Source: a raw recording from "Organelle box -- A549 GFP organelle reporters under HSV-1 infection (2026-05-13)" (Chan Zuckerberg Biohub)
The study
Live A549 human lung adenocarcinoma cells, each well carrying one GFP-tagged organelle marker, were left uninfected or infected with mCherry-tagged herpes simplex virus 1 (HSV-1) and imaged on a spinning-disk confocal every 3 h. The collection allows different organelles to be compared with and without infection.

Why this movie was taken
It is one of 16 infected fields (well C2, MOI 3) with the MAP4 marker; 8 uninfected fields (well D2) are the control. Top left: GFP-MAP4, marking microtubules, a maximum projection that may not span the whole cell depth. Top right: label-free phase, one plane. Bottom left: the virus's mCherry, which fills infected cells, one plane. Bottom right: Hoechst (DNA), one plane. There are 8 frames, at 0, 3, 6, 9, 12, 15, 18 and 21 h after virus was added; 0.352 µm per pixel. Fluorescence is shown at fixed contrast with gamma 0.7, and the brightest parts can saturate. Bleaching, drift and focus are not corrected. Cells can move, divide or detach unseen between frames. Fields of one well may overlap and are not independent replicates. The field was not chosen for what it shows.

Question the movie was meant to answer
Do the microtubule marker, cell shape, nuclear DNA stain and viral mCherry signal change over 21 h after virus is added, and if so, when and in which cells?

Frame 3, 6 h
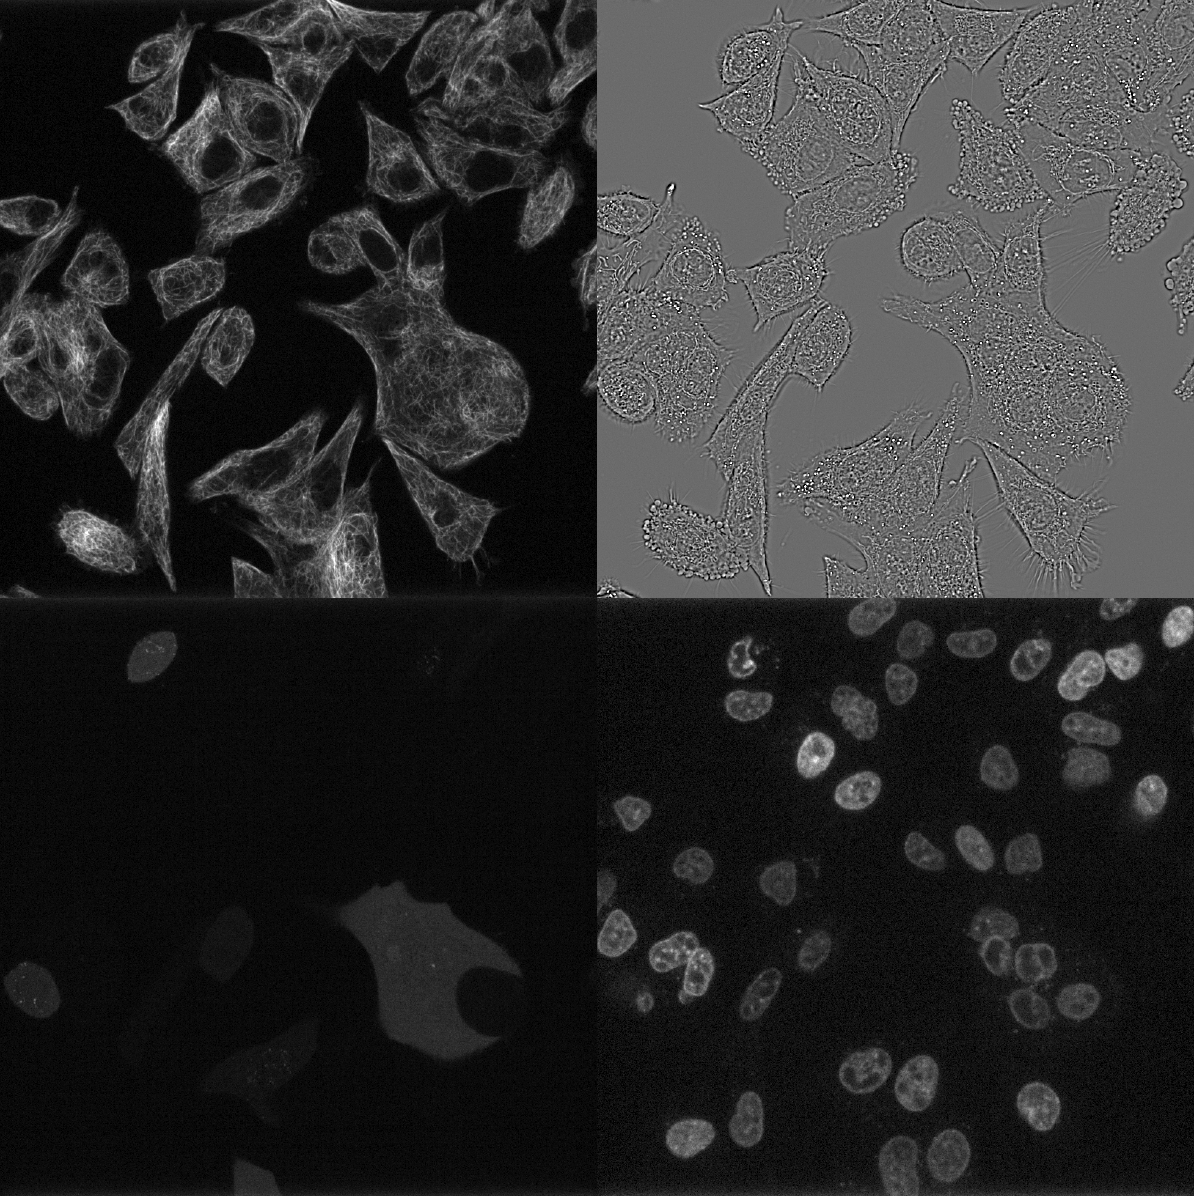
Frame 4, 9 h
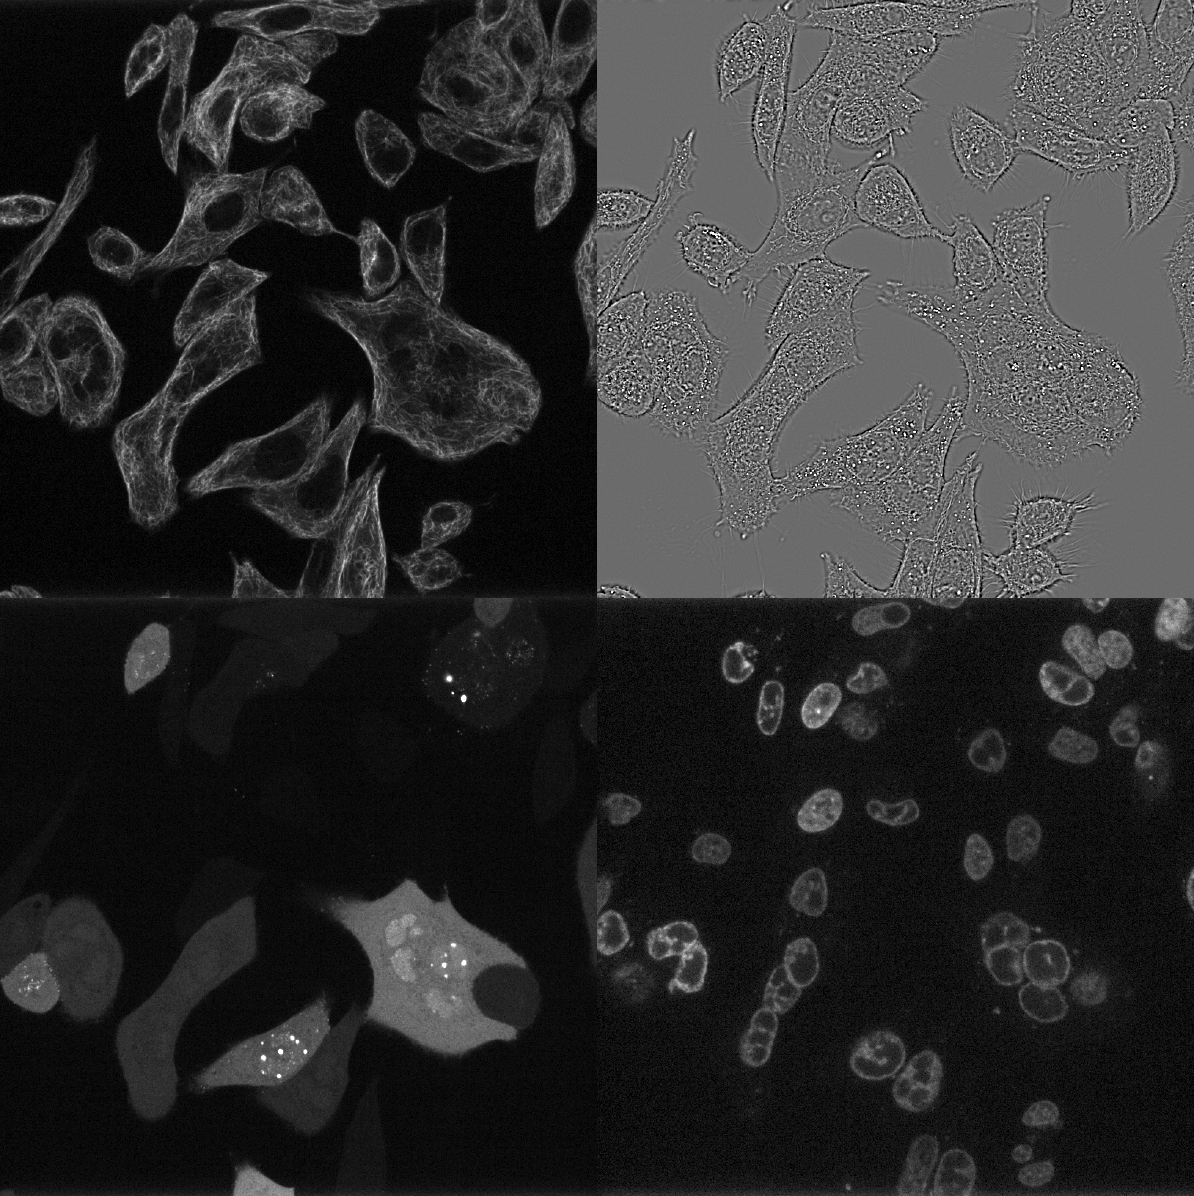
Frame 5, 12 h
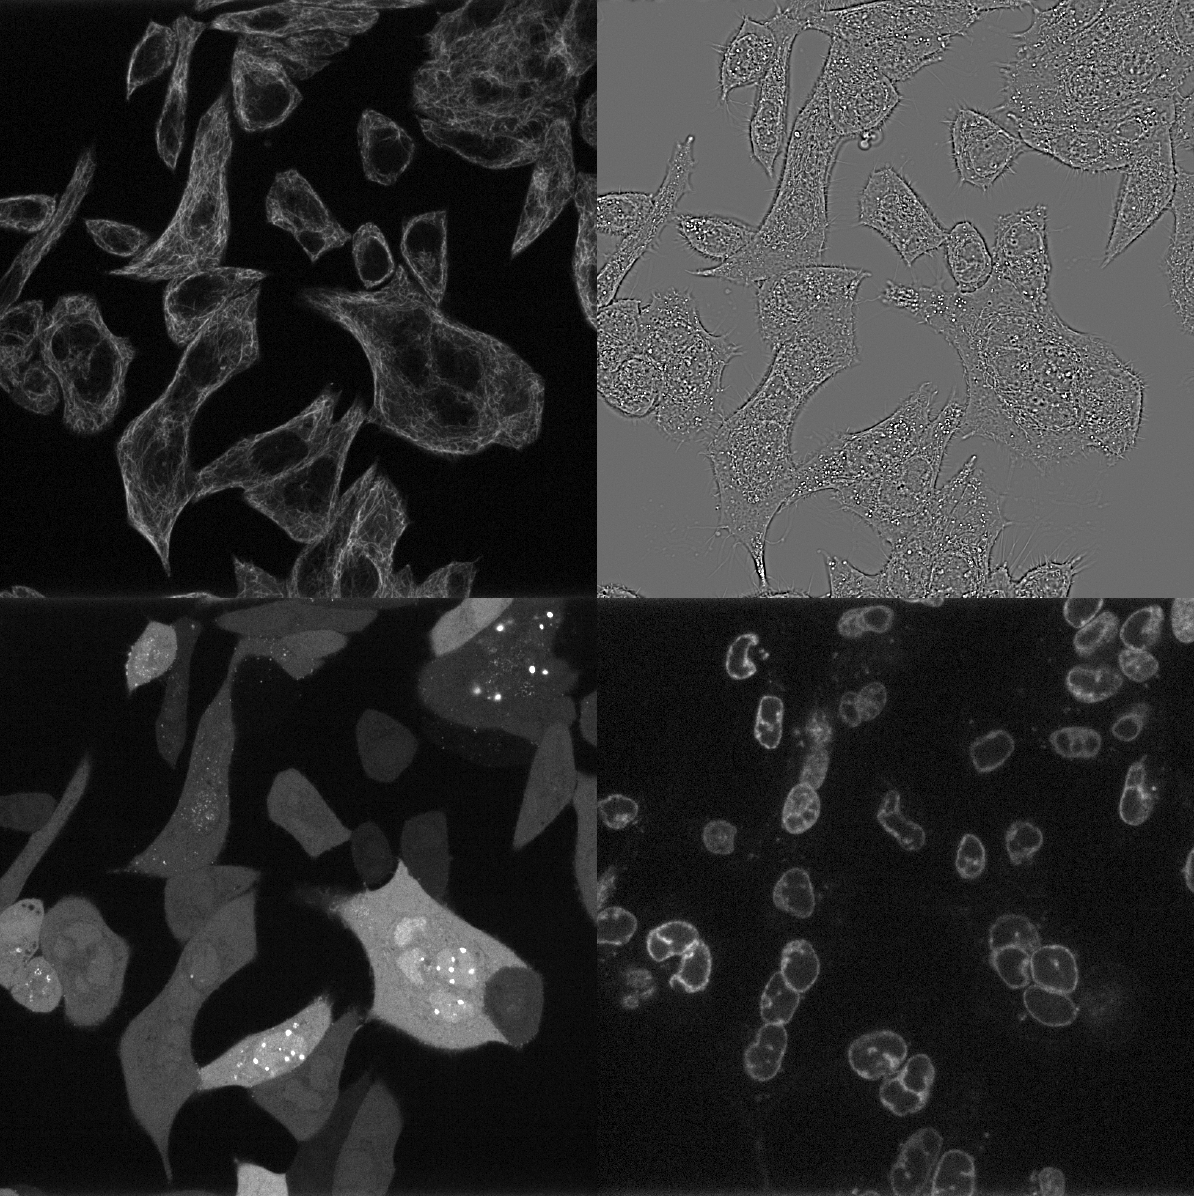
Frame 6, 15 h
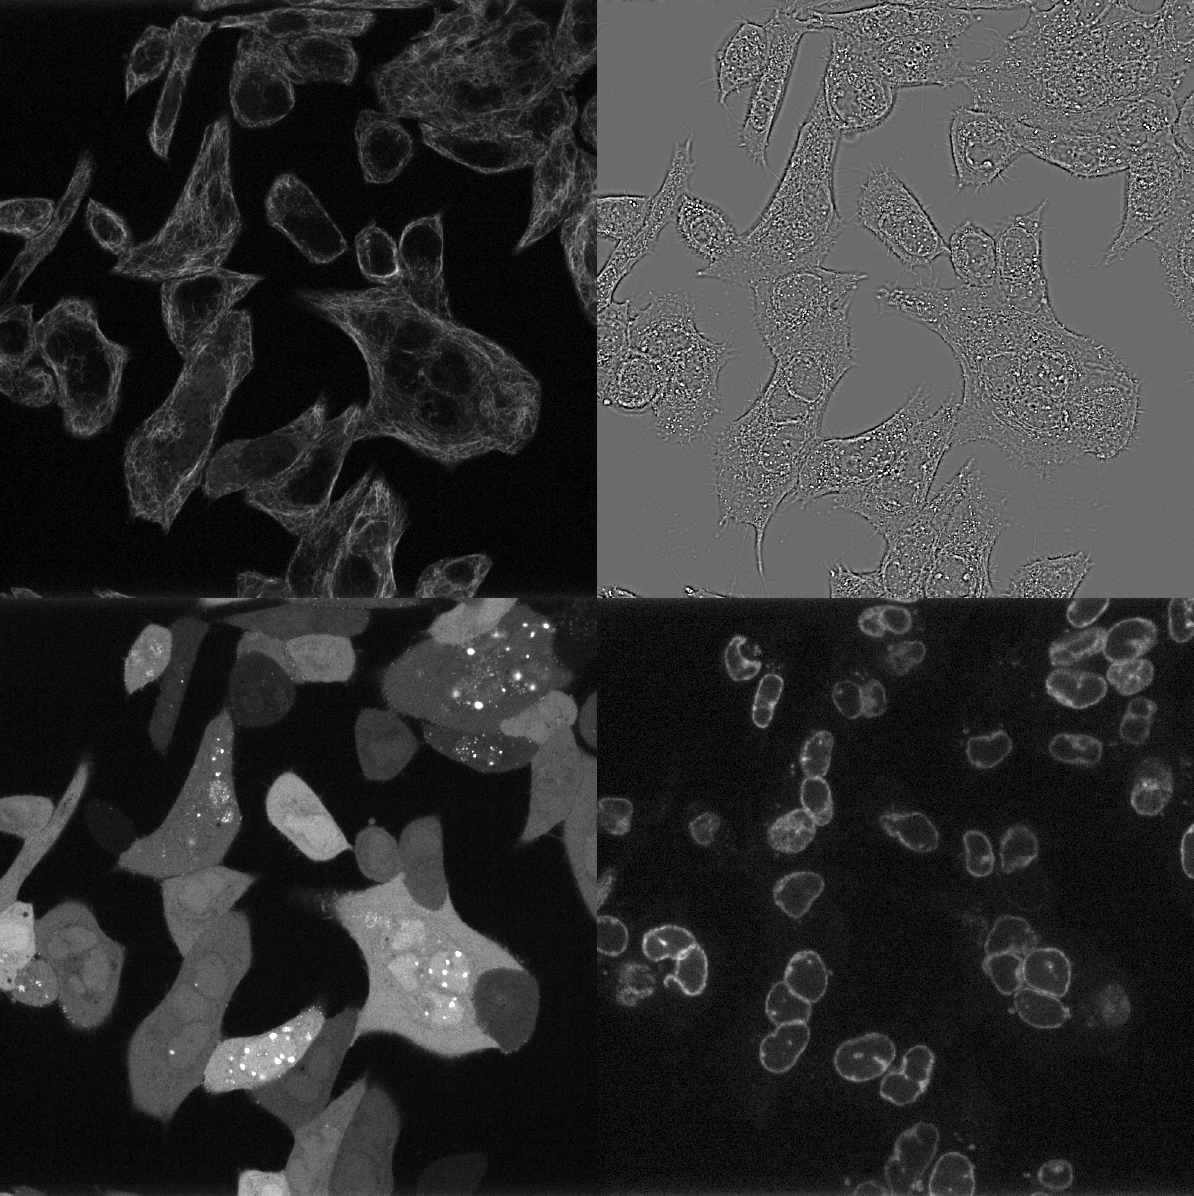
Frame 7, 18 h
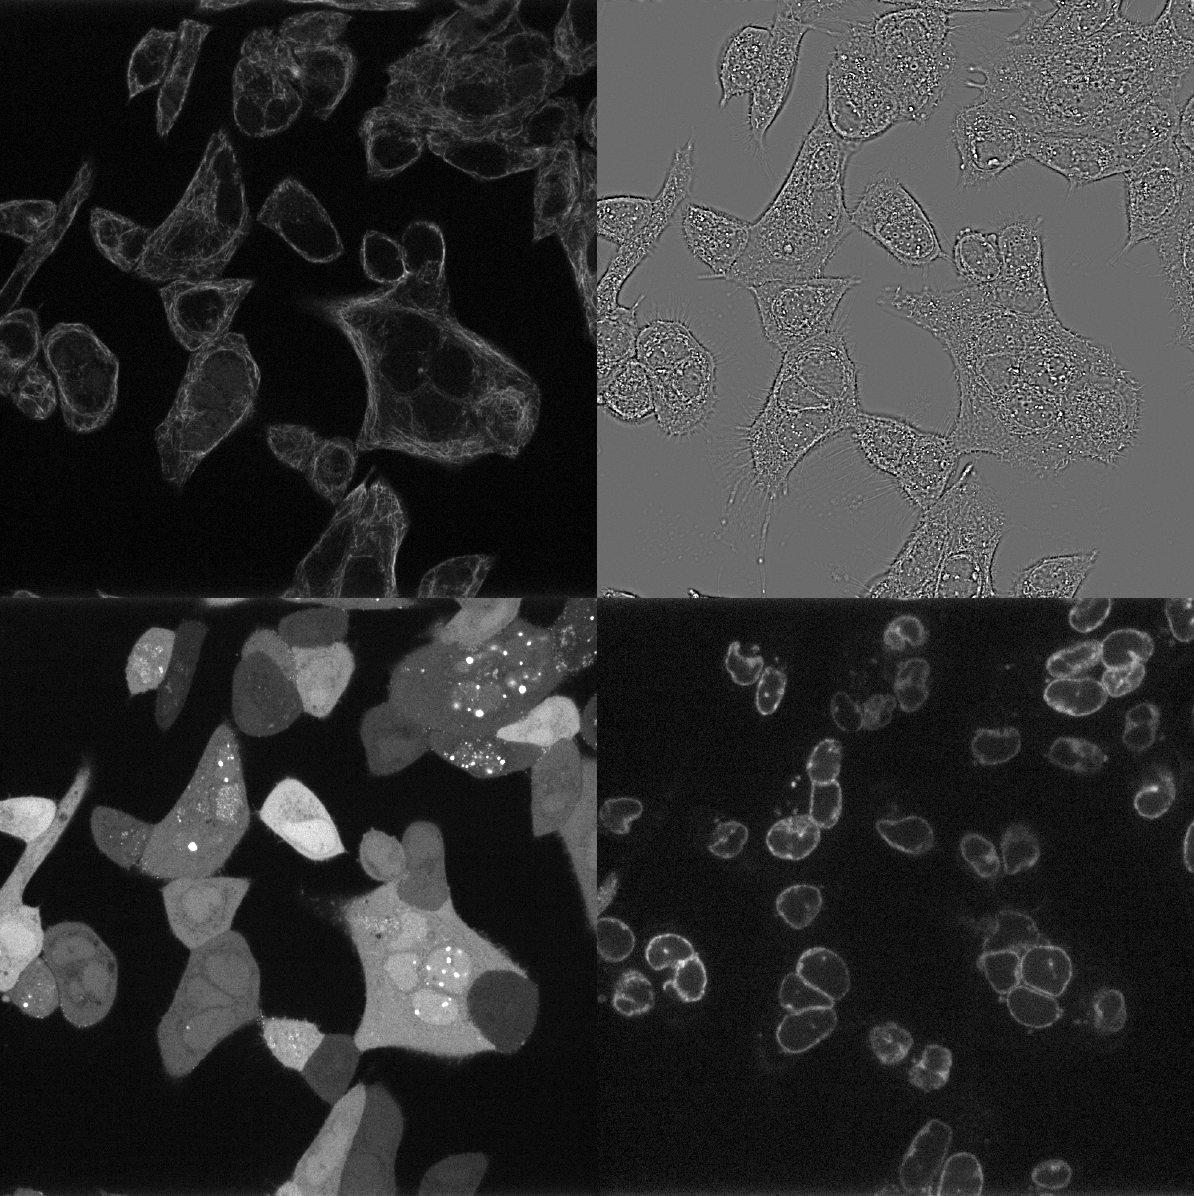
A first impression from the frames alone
Probable fusions cluster between 6 and 12 h, while most later contacts stay unmixed. New evenly shared mCherry territories appear at 6, 9 and 12 h. From 15 to 21 h many touching positive cells keep different levels: the small late cell beside the upper-left fused cell, the central bright cell after it reaches that fused cell, the rounded cells in the upper clump, and the lower neighbour of the upper-right syncytium. Inference: fusion competence may be limited to an early window, or may fall once both partners are infected, as gD receptor interference would predict. An alternative is that late-retracting cells simply have poorer contacts.

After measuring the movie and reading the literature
Early herpes cell mergers, but no proven cutoff
In herpes-infected lung cells every convincing merger of neighbours happened by 12 hours and none was certain later, but mergers were so few (3 of 111 early contacts, 0 or 1 of 155 later ones) that a true loss of the ability to fuse cannot be told from chance or from easier detection early on.

The tests the claim needs come out weak. The direct comparison of level-equalising contacts before and after 12 h shows no difference: 15/111 vs 15/155, p=0.33. Firm merges after review are 3/111 vs 0/155 (p=0.072), or vs 1/155 with one possible late event (p=0.31). Review was by eye and not blind, in four fields of one well. A time-lapse every few minutes, a membrane marker and added fresh cells would be needed, and cannot be had here.

What is seen nevertheless leans towards the first reader's observation. In the main field the first syncytium forms between 3 and 6 h from two separate, already multinucleate units, and the upper-left syncytium between 9 and 12 h. Three more firm merges occur at 9-12 h, two in C_2_13 and one in C_2_10, with shared levels persisting at 15 h. I had taken two 15-18 h events as clear late fusions; on recheck they are not. In C_2_11 the levels cross and a boundary returns by 21 h. In C_2_13 the boundary disappears, but the bright cell's nucleus leaves the plane, so fusion is only possible.

The 'late contacts stay different' half is mixed. The central bright cell stays distinct, but the small cell beside the upper-left syncytium reaches its level by 21 h and the upper-right lower neighbour is close throughout. Early contacts also persist unmixed: the round cell within the first syncytium stays separate from 6 to 21 h. Not mixing is therefore the usual outcome at all times.

Early contacts equalise more than non-touching pairs (p=0.0017), late ones do not (p=0.21), but pairs share nuclei, and the early excess is not significant when both partners are positive (p=0.19). In all four 9-12 h merges measured, the dimmer partner was below 40 units, some near background. I infer that merging is mainly seen with a dim, perhaps newly infected, partner. Such partners are nearly gone later, and merges with them are the easiest to recognise, so biology and detection cannot be separated.

Receptor interference is untested: neither gD nor nectin-1 is imaged. Nectin-1 loss and superinfection block by 6 h are known in keratinocytes (PMC10950026). That paper concerns entry; what remains new is only a small, inconclusive per-contact count in A549. The record has no paper.

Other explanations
1) Fusion competence falls because infected cells lose receptor or carry gD (the reader's idea): about 25%. For: 0-1 of 155 late; dim partners in the firm merges fit it; nectin-1 loss is published (PMC10950026). Against: raw rates equal (p=0.33), firm rates not significant (p=0.07-0.31); gD and nectin-1 not imaged; the round cell was unmixed from 6 h.
2) Poorer contact after late retraction: about 15% as main cause. Against: several late unmixed pairs have long tight interfaces. Contact length not measured.
3) Constant low rate and chance clustering: about 10%; compatible with p=0.07-0.31.
Contributors: chance equality (non-touching pairs equalise in 210/3759 early, 473/6617 late), overlap in depth, mistracked nuclei, and territories already multinucleate at 0 h (partly true of the first syncytium).

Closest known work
Nearest opened: PMC10950026. New gD removes nectin-1 from infected keratinocytes by 6 h; superinfection falls at 4 h and is gone by 6 h. Same: time-dependent closure of infected cells. Different: virus entry, not cell-cell fusion. Left as new: only a weak, non-significant per-contact count in A549.
PMC4810564 (passages opened): timing of superinfection exclusion in HSV-1/PRV; gD-independent. Different: coinfection, not fusion.
PMC13556964 (passages opened): review; infected cells fuse with adjacent uninfected tumour cells. Same direction as the dim-partner merges; passages read give no per-contact time course.
PMC9241892, PMC10675736, PMC10892784: abstracts/openings only, not opened.
Nine searches showed no per-contact HSV-1 fusion rate over time.

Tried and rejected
My own first conclusion, that two clear late merges refute the window, is withdrawn: nucleus tracking and the 21 h frame turned one into level crossing and the other into a possible merge. Equal mCherry alone is not a fusion test (null 5.6% early, 7.1% late). The early excess over that null (p=0.0017, late p=0.21) uses non-independent pairs and mostly vanishes when both partners are positive (p=0.19). A difference between those two p values is not a test of time; the direct test is p=0.33. The scorer missed the visible upper-left merge (nucleus linking), so sensitivity is incomplete. Some sampling boxes in checks fell outside cells and were discarded; the step statistic in a check was confounded. Not run because the data do not allow it: 10-min sampling, membrane marker, added uninfected cells, gD/nectin-1 staining. Not run: contact length, blind scoring, the other 12 infected fields.
Can processing create it? The fixed gamma was inverted before measurement; few pixels saturate (0.35% or fewer). One mCherry plane and 3 h sampling can create or hide a merge, and low early signal near background can make dim levels look equal.

